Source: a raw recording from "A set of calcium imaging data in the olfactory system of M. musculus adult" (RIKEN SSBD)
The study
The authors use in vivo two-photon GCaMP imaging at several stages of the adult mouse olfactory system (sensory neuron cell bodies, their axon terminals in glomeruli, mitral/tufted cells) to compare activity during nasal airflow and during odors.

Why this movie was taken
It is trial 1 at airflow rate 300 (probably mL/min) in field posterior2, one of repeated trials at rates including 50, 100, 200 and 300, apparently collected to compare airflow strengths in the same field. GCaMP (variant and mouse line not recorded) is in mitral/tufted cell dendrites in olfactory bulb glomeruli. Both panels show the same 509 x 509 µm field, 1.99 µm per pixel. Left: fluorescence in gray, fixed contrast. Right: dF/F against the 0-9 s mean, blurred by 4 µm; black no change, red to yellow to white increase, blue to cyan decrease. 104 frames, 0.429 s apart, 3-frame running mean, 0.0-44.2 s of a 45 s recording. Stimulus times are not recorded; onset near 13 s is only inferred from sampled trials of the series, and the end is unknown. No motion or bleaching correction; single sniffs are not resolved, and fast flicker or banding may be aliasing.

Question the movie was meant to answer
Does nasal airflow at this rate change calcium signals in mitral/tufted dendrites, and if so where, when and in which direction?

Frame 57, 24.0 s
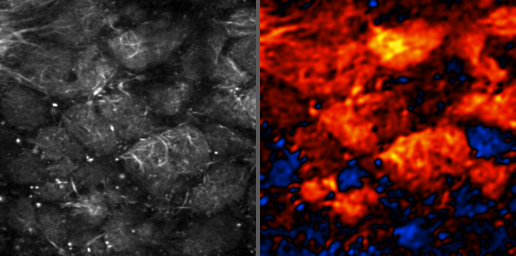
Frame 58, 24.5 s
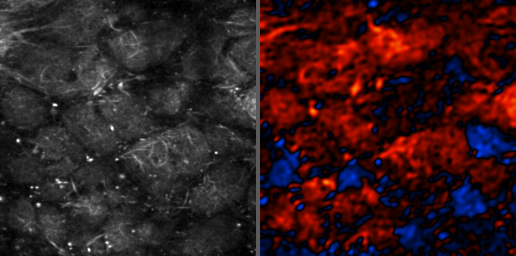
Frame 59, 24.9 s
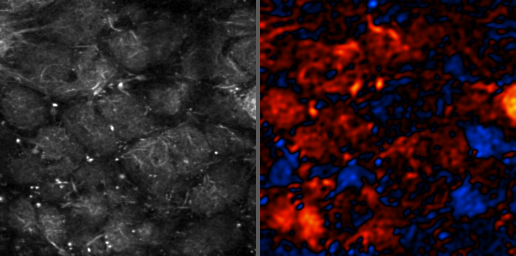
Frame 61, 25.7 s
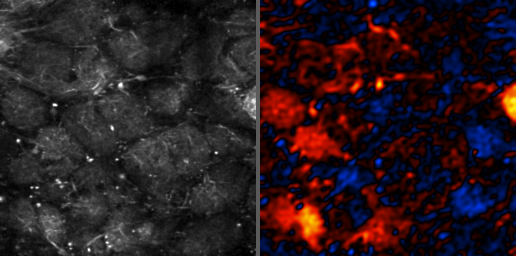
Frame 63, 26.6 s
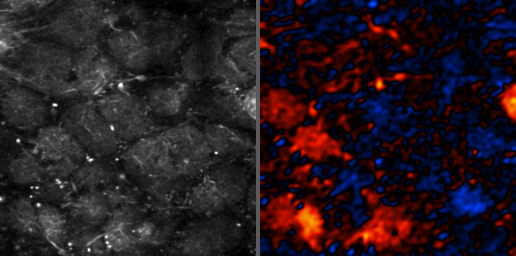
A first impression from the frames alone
The end of airflow switches on a second, partly complementary set of glomeruli. As the shared excitation collapses (23.6-24.9 s), tufts that were weakly excited, faded or suppressed during airflow gain calcium. The edge-side lower-left tuft goes from a dip to about 60% above baseline by 25.7 s, the outermost right-edge tuft nears 70%, and the lower edge follows, then the left-middle glomerulus. The dim left-edge glomerulus responds more to the end than to the flow itself (about 17% against 11%). The signals fill whole tufts, start in turn and last seconds, so bleaching or calcium clearance cannot produce them. According to the notes, repeat trials show the same sequence. The bulb output may therefore carry a map of flow ending as well as a map of flow. Post-inhibitory rebound, restored tonic sensory input, and mechanical or odour transients when the flow stops all remain possible.

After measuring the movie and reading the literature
Some smell-map units respond when airflow apparently stops
In one field of a mouse's olfactory bulb, two or three dendrite clusters brighten about 11 seconds after airflow-driven activity begins, probably because the air stops, and one of them does so abruptly in all six trials examined, even where weak flow's first wave had already faded.

What cannot be tested comes first: there is no valve or breathing trace, no varied flow duration and no no-flow trial. That the late event marks the end of airflow is inferred.

What is seen is robust for one tuft. The edge-side lower-left tuft steps up at 24.2-24.7 s in 6 of 6 trials, reaching +56 to +92%. The dim left-edge glomerulus also steps in 6 of 6, but modestly, and exceeds its onset peak only at rate 300. The lower edge steps in 5 of 6, the right-edge tuft in 3 of 6 and the left-middle glomerulus in 3 of 6. Later control windows contain steps as large as the lower edge's at rates 50-100. The right-edge tuft is clean only at 50-200, since at 300 it wobbles throughout the flow. The first reader's five-member set therefore narrows to two or three reliable members.

Artefact is unlikely. Drift simulation gives at most 4%, aligned bright puncta stay within 6% of baseline, and the gray panel shows the steps. The three-frame mean blurs timing but cannot make a local transient lasting seconds.

The most informative comparison is rate. In the single rate-50 trial the large glomerulus was near baseline by 17 s and the tissue around the responding tufts is flat at 24 s, yet the lower-left, right-edge and left-edge tufts still step. A simultaneous collapse of shared excitation is not required. The simplest account is an OFF response after 10-11 s of flow; a fixed delay from onset remains possible.

The cause is untested. The lower-left tuft is suppressed at first and escapes earlier when flow is weaker: 17.6 s at 50, 20.6 s at 100, about 24 s at 200-300. That fits inhibition that tracks surrounding activity. But it steps again at 24 s when already above baseline, and the left- and right-edge tufts were not suppressed, so visible rebound does not cover the set. Returning air or odour, a valve transient or resumed breathing could supply sensory input. A pressure transient growing with rate does not fit the lower-left tuft, but the left and lower edges do grow with rate.

'Complementary' overstates the maps: their correlation is near zero at 100-300 and +0.57 at 50.

The nearest paper opened, PMC13066794, reports anticorrelated ON and OFF glomerular ensembles for odours in the same dendrites; PMC3578271 proved odour OFF responses with varied durations. What is left as new is a probable airflow OFF response in a few tufts of one field. The likely source paper (Iwata et al. 2017) could not be read, so it may already show this.

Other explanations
1. Sensory input at the stop (air or odour returning, valve transient, restored breathing), about 40% as the mechanism. For: step at all rates, including unsuppressed tufts. Against a simple pressure transient: EL's late peak is larger at weak flow (0.92 at 50, 0.56-0.61 at 300); but LE and LO scale the other way, so this does not exclude it. Needs axon-terminal imaging and a breathing trace.
2. Fixed delay from onset, about 15%. For: apparently constant duration. Against: coincides with the abrupt end of flow-driven activity at 200-300. Not testable here.
3. Spontaneous activity: <2% for EL; not excluded for LM, nor for LO at 50-100, where later control steps are as large.
4. Motion, focus, display: <3%. Aligned puncta within 6% of baseline and persistent, gray panel agrees, shift effect at most 0.036.
5. RE at 300: another cycle of its roughly 3 s wobble, possibly aliased sniffing. As likely as an OFF response there.
6. Processing: the 3-frame mean can blur times by about 0.4 s and the 0-9 s baseline can scale amplitudes, but neither creates a local transient lasting seconds. The 4 um blur and edge position can mix RE with its neighbour.

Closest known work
Nearest opened: PMC13066794 (passages read). M/T glomerular dendrite calcium in mouse bulb; ON and OFF ensembles after odour are nearly mutually exclusive and anticorrelated; release of inhibition is proposed. Same: cell compartment, OFF set, rebound after suppression. Differs: odour in an airstream, not the end of airflow itself; no flow-rate series. Left as new: a probable OFF response to airflow, present after weak flow's ON response has faded.
PMC3578271 (passages read): juxtaglomerular odour OFF cells, with three durations proving they follow offset (the test missing here), rebound in 4 of 7 inhibited cells.
PMC6397952 (passages read): M/T cells selective for odour decrements; spikes.
PMC8059884 (passages read): M/T suppression nearly always mirrored in glutamate input, which favours a sensory contribution.
PMC3610170 (passages read): apparent offset responses from sniff bursts in awake mice; a warning here.
PMC3027679 (passages read): nasal flow rate changes rat bulb activity, also with deodorised air; no OFF map in the passages read.
PMC13116878 (passages read): basal glomerular activity depends on airflow; no offset.
PMC8691435 (opening only, not opened): honeybee clean-air glomerular patterns.

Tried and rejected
- Lateral drift: simulated effect at most 0.036.
- Focus change: apparent 15-17% loss in puncta at 300 shrinks to at most 6% after alignment.
- Spontaneous activity for the whole pattern: pre-stimulus maps uncorrelated.
- Clearance or unmasking: rejected by rate 50.
- Pure visible rebound for the whole set: LE and RE not suppressed.
- Strong complementarity: map correlations near zero at 100-300, positive at 50.
- LM as a member: 3 of 6 raw, fails at rate 50 after surround subtraction.
- A fixed order across tufts: near the time resolution and changes with rate.
- Surround subtraction as stand-alone proof: inflated where the surround falls.

